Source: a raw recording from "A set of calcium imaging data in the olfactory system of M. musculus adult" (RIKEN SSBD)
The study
The dataset holds in vivo two-photon GCaMP recordings from sensory neuron cell bodies, their axon terminals in glomeruli, and mitral/tufted cells of adult mice. It compares activity during nasal airflow with activity during odors at several dilutions.

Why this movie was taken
It is one trial of many, with an increase in nasal airflow as the stimulus (rates unknown); other trials use odors such as benzaldehyde. It shows olfactory bulb glomeruli; the labeled structures are inferred to be mitral/tufted cell dendrites. GCaMP variant and genotype are not given. Artificial sniffing is inferred at one cycle per 0.6 s. Stimulus times are not recorded; onset at about 43 s is inferred from other trials in the series, and the end is unknown. Both panels show the same 493 x 24 µm strip (0.66 µm per pixel, enlarged 3x). Top: fluorescence in gray. Bottom: dF/F against the mean of 36-41 s: black no change, red +30%, yellow +80%, white +150% or more, blue -25%, cyan -50%. It is blurred by 4 µm, without offset subtraction. Each of 265 frames averages 3 scans, 0.105 s apart, covering 36.0-63.8 s of a 70 s recording. Motion and bleaching are not corrected, so drift can mimic signal. The trial was not chosen for its content and may be uneventful.

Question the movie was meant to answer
Does glomerular calcium signal change when nasal airflow is increased, and if so where, when and in which direction?

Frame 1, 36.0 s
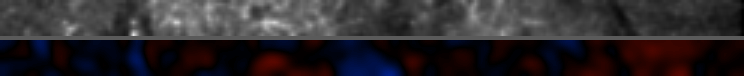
Mitral and tufted cells, the bulb's output neurons, probably supply the labelled processes here, spreading their apical dendrites through glomeruli. In each glomerulus, axons from sensory neurons that share one odorant receptor release glutamate onto these tufts, while periglomerular and short-axon cells restrain both the axon terminals and the tufts. GCaMP brightens as calcium enters the dendrites through synaptic receptors and voltage-gated channels, so it reports drive minus inhibition, smoothed over hundreds of milliseconds. Because mouse glomeruli are typically 50-100 µm wide, this 24 µm strip cuts a slice through several neighbours.

The experiment will raise nasal airflow without a named odor. Other work shows that many olfactory sensory neurons respond to mechanical pressure as well as odorants, so stronger flow could excite some glomeruli, and lateral inhibition could suppress others.

For now the network is in its pre-stimulus state. The dendrites have enough resting fluorescence to show bright, textured neuropil separated by dimmer gaps, perhaps glomerular borders or vessels. Calcium is only modestly above the baseline mean in some patches, including a broad one near one end of the strip, and below it in others. This mixture could be ongoing sniff-coupled activity, but a single frame cannot separate that from noise or slight tissue movement.

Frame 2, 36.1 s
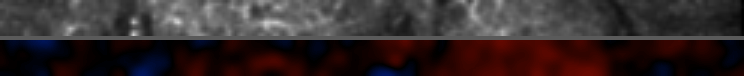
Well before the inferred airflow increase, one stretch of dendritic neuropil rises together to modestly above its baseline mean, by less than about 30%. It spans roughly 120 µm and ends near the dark gap that may be a glomerular border or vessel. That is about the width of one large glomerulus or two neighbours, so the tufts there could be sharing a burst of receptor-axon input in phase with the ongoing sniff cycle. Mitral and tufted cells of one glomerulus are also known to be coupled through gap junctions and glutamate spillover, which would help them rise together.

The evidence is still weak. The texture of the neuropil changes slightly, so tissue movement could contribute. The patch near the end of the strip that I noted earlier has largely faded within 0.1 s, faster than most GCaMP signals decay, so it was probably movement or noise. Sniff-driven calcium should recur about every 0.6 s in the same place.

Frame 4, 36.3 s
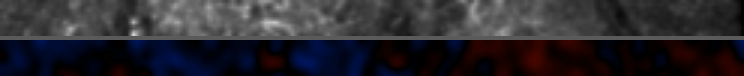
The tufts that rose together are now returning toward their baseline mean. They held their elevation of about 9% for 0.1 s, then dropped across the whole stretch to about 3%, leaving only weak patches by 36.3 s. The large region of bright neuropil on the other side of the dim gap slips from about 1-2% above to 3% below its own mean over the same interval. If this is neural, it could be the falling phase of a sniff cycle, when receptor-axon glutamate release wanes and dendrites clear calcium. Because the baseline averages several cycles, a dip below it would then be an ordinary trough and need not mean active inhibition.

The fall also spans tufts that had not risen clearly together, so a small axial movement of the tissue remains possible. A general brightness fluctuation fits less well, because neuropil beyond the oblique band does not fall with it. The first stretch still sits above its neighbours, so a local component may persist; a return near 36.7 s would favour sniff coupling.

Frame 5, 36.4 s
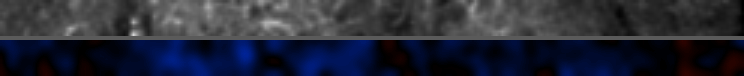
The tufts that had been elevated finish their fall and dip slightly below their baseline mean, joining the bright neuropil across the dim gap, which falls further. The first stretch goes from about 3% above to 3% below its mean, a second step as large as the one just before it, and its partner reaches about 7% below. The local component I thought might persist has gone.

A common trough of the sniff cycle, with less glutamate from receptor axons and calcium leaving the dendrites, could lower several glomeruli together. The whole swing is only about 12 percentage points over 0.2 s, which a fast GCaMP can follow. Fine processes stay within about 0.2 µm of their places, so sideways movement cannot account for a drop this even, although a slight change of focus could add to it. Neuropil toward both ends stays near its mean, which again favours something local to these two stretches. Nothing here suggests active inhibition, and the inferred airflow increase is still more than 6 s away.

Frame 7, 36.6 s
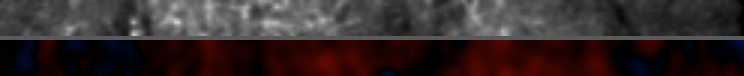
Tufts in two neighbouring stretches swing from slightly below to modestly above their baseline mean, by about 5-7% on average. The rise passes through a patchy intermediate at 36.5 s, then becomes broad on both sides of the dim gap. One stretch is the one that rose at 36.1 s, so its return about 0.5 s later roughly fits the 0.6 s sniff cycle and modestly favours sniff coupling. In that reading, each inhalation drives receptor axons to release glutamate, and calcium enters the tufts within 0.1-0.2 s, a plausible rise time for GCaMP.

Neuropil toward both ends stays around its mean, which argues against a uniform brightness change and would fit glomeruli differing in airflow sensitivity. The large bright region joins more strongly than before. Its processes have moved by no more than about 0.2 µm, so sideways movement explains little of this, although a small focus change remains possible. One recurrence cannot yet separate rhythmic input from rhythmic movement.

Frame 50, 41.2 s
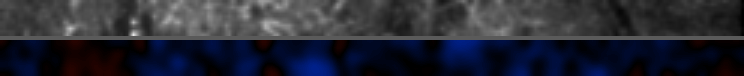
The glomerular network is still cycling around a largely unchanged resting state, with no sign yet of a response to airflow. The tufts on both sides of the dim gap pass together from below their baseline mean, at about 40.6 s, to 7-9% above it at 40.9 s, then back below by 41.2 s. The crests recur every 0.60 s, as the inferred sniff does, and swing by about 11-12 percentage points from trough to crest, so the rhythm is real and not chance flicker. Neuropil beyond the far oblique dark band takes almost no part in it.

Receptor-axon input at each inhalation is the likelier cause. The swing is nearly even across the full width of each stretch and stops at its borders, while fine processes move by only about 0.1 µm with each cycle, too little sideways movement to produce it. A rhythmic focus change is not fully excluded. The smaller stretch also slides slowly, its cycle average falling from about 2% above baseline to 3% below over these 5 s. That could be tissue drift or slowly waning drive. A true airflow response must exceed this cycle or alter its mean abruptly.

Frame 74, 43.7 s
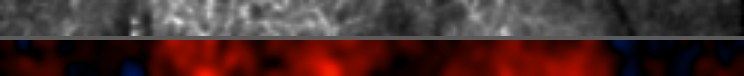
The tufts on both sides of the dim gap may be starting a response to airflow, though one frame of shared elevation cannot establish it. Both stretches are below their baseline mean at 43.1 s. The large bright region then rises alone, peaks at about 7-8% at 43.4 s and relaxes, while its partner stays low, so the two are less synchronous here than in the cycles noted earlier. Between 43.6 and 43.7 s both jump together to about 14% above baseline on average, with small spots higher, stopping sharply at the oblique dark band.

Stronger flow probably could do this by recruiting mechanosensitive receptor axons, whose glutamate would drive calcium into the tufts of some glomeruli but not others. The near-stationary landmarks argue against large sideways movement, but focus shift remains possible. The jump comes only 0.3 s after the preceding peak, out of step with a simple 0.6 s cycle. It covers about 16-18 percentage points in one 0.1 s step, more than a whole resting swing, and tops every earlier crest of either stretch, none of which passed about 10%. Persistence through the next trough would favour a response.

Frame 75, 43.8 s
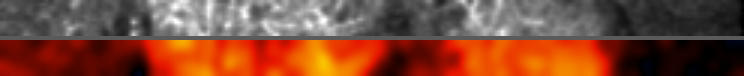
The tufts on both sides of the dim gap now mount a response well beyond their resting cycle. Within 0.1 s both stretches roughly triple their elevation, from about 14% to about 45% above baseline, with parts of the larger one near 60%, whereas resting crests stayed near 10%. This meets the size criterion I set at 41.2 s and makes an airflow response likely, at about the inferred onset.

The same fine processes brighten within about 0.3 µm of their previous positions, and neuropil beyond the oblique band stays near baseline. Calcium entry therefore explains this better than movement, although a small focus change could add to it. Stronger flow probably recruits mechanosensitive receptor axons, or carries in more ambient odor, and their glutamate depolarizes the tufts. Other work found airflow responses in receptor axons of about half of glomeruli, and in mitral-cell dendrites of more (PMC13116878). External tufted cells are known to amplify such input across a glomerulus, which could help each stretch, about 160 and 110 µm long, rise as a unit. Near-end neuropil and the gap itself rise more weakly, each to about 13-14%, and no region is clearly suppressed. Whether the calcium outlasts one sniff remains to be seen.

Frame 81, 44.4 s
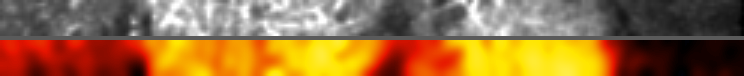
The tufts on both sides of the dim gap hold their calcium through a sniff trough, so the airflow response is sustained, meeting the persistence test I set at 43.7 s. Both stretches climb to about 70-80% above baseline by 44.0 s, relax to roughly 50-65% at 44.2 s, then recover by 44.4 s, when the smaller one matches its first peak. Even the trough lies well above every resting peak. Each inhalation probably adds receptor-axon glutamate before calcium clears and GCaMP unbinds it, so successive inputs summate into a rippled plateau.

Neuropil at the near end follows weakly, reaching about 27% and losing about two fifths of that in the trough, against about a quarter in the main stretches. A less sensitive glomerulus might do this, though breathing movement could add to it. The gap's neuropil, at about 14% at 43.8 s, climbs to about 30% and stays there with almost no trough; this may be processes crossing between glomeruli or out-of-focus light. Beyond the oblique band calcium barely changes, so the response remains selective, without clear suppression.

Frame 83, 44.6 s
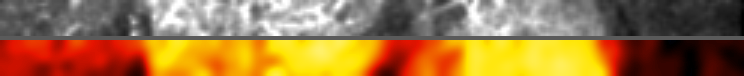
The tufts on both sides of the dim gap reach the crest of a second calcium wave and hold it. The rise slows after 44.4 s: both stretches gain about 9 more percentage points by 44.5 s and then level off, at about 75% above baseline in the larger stretch and 90% in the smaller. This crest follows the 44.0 s peak by about 0.5-0.6 s, which supports sniff-locked input riding on a sustained response. It stands about 5-10 percentage points above the first, so calcium still accumulated a little from one sniff to the next, although entry and clearance are probably approaching balance.

Within the larger stretch, the half beside the gap stays more strongly raised than the other, about 85% against 70%, with a weaker strip between them. Each half is roughly 75 µm long, so these could be two glomeruli with different drive, though differences in resting fluorescence can also alter dF/F.

Near-end neuropil rises again to about 26%, following the same rhythm weakly without exceeding its first crest. Neuropil beyond the oblique band stays within about 5% of baseline, without clear suppression.

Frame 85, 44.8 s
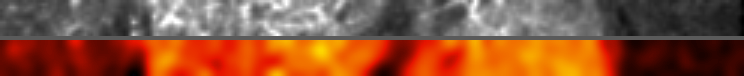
The tufts on both sides of the dim gap now shed calcium after the second crest, while staying well above rest. Both stretches fall from about 75-90% to roughly 45-55% above baseline over 0.2 s, slightly below the 44.2 s trough and about 0.6 s after it. This supports an airflow plateau rippled by each sniff, although the minimum may not yet be reached. Receptor-axon glutamate release probably wanes between inhalations, perhaps helped by periglomerular inhibition, while pumps clear calcium. Losing nearly two fifths of the signal in 0.2 s is plausible for a fast GCaMP.

The fall is nearly proportional everywhere: the larger stretch's outer half loses about 40% of its signal, and the half beside the gap and the smaller stretch about 38%. Near-end neuropil loses about two fifths of its small elevation as well. Fine processes stay within about 0.3 µm of their places, so a shared withdrawal of sniff-locked drive fits better than movement, and the near end looks like a weaker follower of the same input. The gap's neuropil falls least. Beyond the oblique band, calcium stays near baseline.

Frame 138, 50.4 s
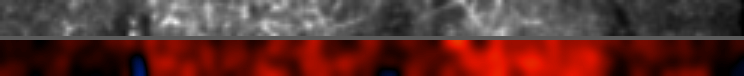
The tufts on both sides of the dim gap have lost much of their airflow response over about 5 s, but still follow the sniff rhythm above rest. The decline is steepest first, with a time constant of roughly 2-3 s, and shows no abrupt step. Crests reach about 30-40% above baseline near 50.0 s, instead of 75-90%, and fall to roughly 10-20% by 50.3 s. The ripple is now about 20 percentage points, down from about 30, so the sustained component has shrunk most, and any balance at 44.6 s was only temporary.

Receptor adaptation, or GABA and dopamine from local interneurons reducing axonal glutamate release, could cause this while airflow continues. After prolonged odor, reduced glomerular responses were traced mainly to the periphery (PMC4585128), which favours receptor adaptation without showing it here. A single end of the airflow should have produced a step. Bleaching alone fits poorly, because neuropil beyond the oblique band has not declined.

By 50.4 s the smaller stretch is recovering more strongly, suggesting glomerular differences. Near-end neuropil is back around baseline, dipping in the same trough, while neuropil beyond the band rises by a few percent then. That opposite timing could reflect tilt or focus movement, so it is not good evidence for inhibition.

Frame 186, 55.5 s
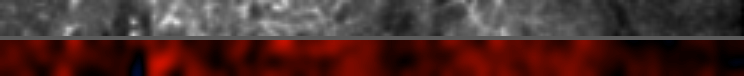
The tufts on both sides of the dim gap have lost most of the rest of their airflow response, though they are not quite back to the resting cycle. The decline is not steady: from about 51.5 to 54.2 s both stretches hold a low plateau, cresting at about 20-28% with each sniff, before weakening again. Their last crest, at 55.3-55.4 s, is about 16-18% above baseline, still nearly twice the strongest resting crests. At the 55.1 s trough both stretches lie about 5% above baseline, and by 55.5 s they are falling again. That ripple of about 12 percentage points is close to its resting size, so each sniff adds less calcium than earlier in the response.

A plateau after a fast early decline fits continuing airflow onto partly adapted receptors, perhaps with presynaptic inhibition, although flow itself was not recorded. The two stretches now reach similar heights, so the smaller one's earlier advantage has faded.

One edge of the larger stretch stays about 18% up even in the trough, beside a dark cleft that stays near or below baseline. Landmarks have slid by about 0.5 µm since onset, so this pairing suggests slight tissue drift more than lingering calcium. No region shows convincing suppression after the response.

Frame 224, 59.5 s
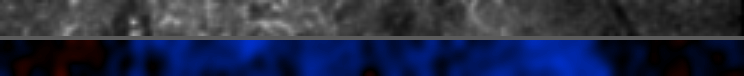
The tufts on both sides of the dim gap step down from a low plateau to a sustained calcium undershoot, in the same territories that responded to airflow. After the 55.4 s crest they fall through two ever lower sniff crests, cross baseline between about 55.6 and 56.4 s, and by 56.9 s lie about 10% below it in the larger stretch and 14% below in the smaller. A drop of 25-30 percentage points within about 1.5 s, after seconds of near-steady cycling, probably marks the end of the extra airflow. The undershoot deepens to about 16 and 20% below at the 59.2 s trough, then partly recovers with the next sniff.

This is the first convincing suppression. Neuropil beyond the band and at the near end stays within a few percent of baseline, so general bleaching fits poorly. Focus also shifts from about 57 s, when a bright process appears within the larger stretch and fine texture matches rest less well, so movement could add to the depth. The ripple, about 5-7 percentage points, is roughly half its resting size, so each sniff probably delivers less drive. Adapted receptor axons, or lingering GABA- and dopamine-mediated presynaptic inhibition, could remove even the resting input included in the baseline. Loss of excitation and active inhibition of the tufts would look alike here.

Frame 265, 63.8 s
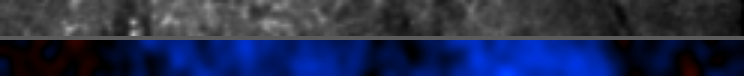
The two responsive groups of tufts remain in calcium undershoot, and neither has begun to recover. Averaged over sniff cycles, the larger stretch stays about 10% below its baseline mean from 57 s to the end, while the smaller one deepens slightly, from about 16 to 18% below. A weak rhythm survives in both: between 63.2 and 63.5 s the larger stretch swings from about 6 to 15% below, and the smaller from about 17 to 21% below, across its whole width.

The difference in depth could reflect differences in receptor adaptation or lingering presynaptic inhibition between glomeruli. Slow drift probably adds to the smaller stretch, which was already sliding before the stimulus and in which a curved process now looks fainter. The larger stretch barely slid then. Its fine texture has largely returned to its earlier match with rest while its depression persists, so focus alone is a poor explanation. Neuropil beyond the oblique band stays near baseline, arguing against general bleaching.

Overall, the tufts responded selectively: calcium rose near 43.7 s, reached 75-90% with sniff-locked ripples, declined over about 12 s, then stepped below rest between 55.5 and 56.9 s. That sequence fits adaptation during airflow followed by its end, although flow was not recorded.

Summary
Mitral/tufted dendrites, the probable labelled processes, collect glutamate from sensory axons in glomeruli, while local interneurons restrain both. Their GCaMP signal therefore reports drive minus inhibition.

From 36 to 43.6 s, tufts on both sides of the dim gap cycled every 0.60 s, swinging about 11-12 percentage points and cresting at 10% or less. The swing was even across each stretch and tissue moved only about 0.1 µm per cycle, so it was probably sniff-driven calcium. From 43.7 s calcium rose steeply, to 72% (larger stretch) and 81% (smaller) above baseline by 44.0 s, then 77 and 90% at 44.5 s. Sniff-locked ripples rode on this plateau. Crests fell quickly to 30-40% near 50.0 s, held at 20-28% from about 51.5 to 54.2 s, and were 16-18% at 55.4 s. Receptor adaptation and presynaptic inhibition could explain this.

Both stretches then stepped down between about 55.5 and 56.9 s and stayed below baseline to 63.8 s, by about 10% (larger) and 17% (smaller), with ripples about half their resting size. In a benzaldehyde trial of the same field the responses begin at 43.6-43.7 s and the larger stretch collapses from about 55.4 s, so the step probably marks the end of the extra airflow.

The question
Yes for the calcium change; its link to airflow is inferred. Calcium changed in both stretches beside the dim gap, upward first: from 43.7 s, unmistakable at 43.8 s, lasting about 12 s. It then fell below baseline by 56.9 s. Near-end neuropil rose to only about 27% and the gap to about 38%, while neuropil beyond the oblique band stayed within about 10%. That far neuropil does respond strongly, though late, in the benzaldehyde trial, so its silence here is not a lack of working indicator. Selectivity and nearly stationary processes argue against movement for the rise; drift could deepen the undershoot. Stimulus times are unrecorded and this is one trial.

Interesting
1. The response decays with a time constant of about 2-3 s to a low plateau, then steps down. This could mean adaptation during steady flow followed by flow offset. I am confident in the two phases and the offset timing, less in the cause of the decay. Recording flow while imaging receptor axons and tufts in two colours would test it.

2. Calcium stays below rest for about 7 s without recovering. Adapted receptors may have lost resting drive, or GABA and dopamine may still suppress axonal release. I am fairly confident for the larger stretch, which was stable beforehand and returns to about baseline after benzaldehyde. The smaller one already slid by about 1 point per second before the stimulus, so part of its deficit may be drift. Longer recordings with a calcium-independent reference fluorophore, plus GABA-B and D2 receptor blockers, would separate these.

3. Neighbouring neuropil differs sharply: two stretches respond, while tissue beyond the oblique band barely does. Receptor identity may set mechanosensitivity, or ambient odor may activate particular glomeruli; both stretches also respond to benzaldehyde, so they are not specialised for airflow. I am confident in the selectivity, not its source. Repeating graded steps of filtered, odor-free air, mapping glomerular borders and comparing odor responses would test it.

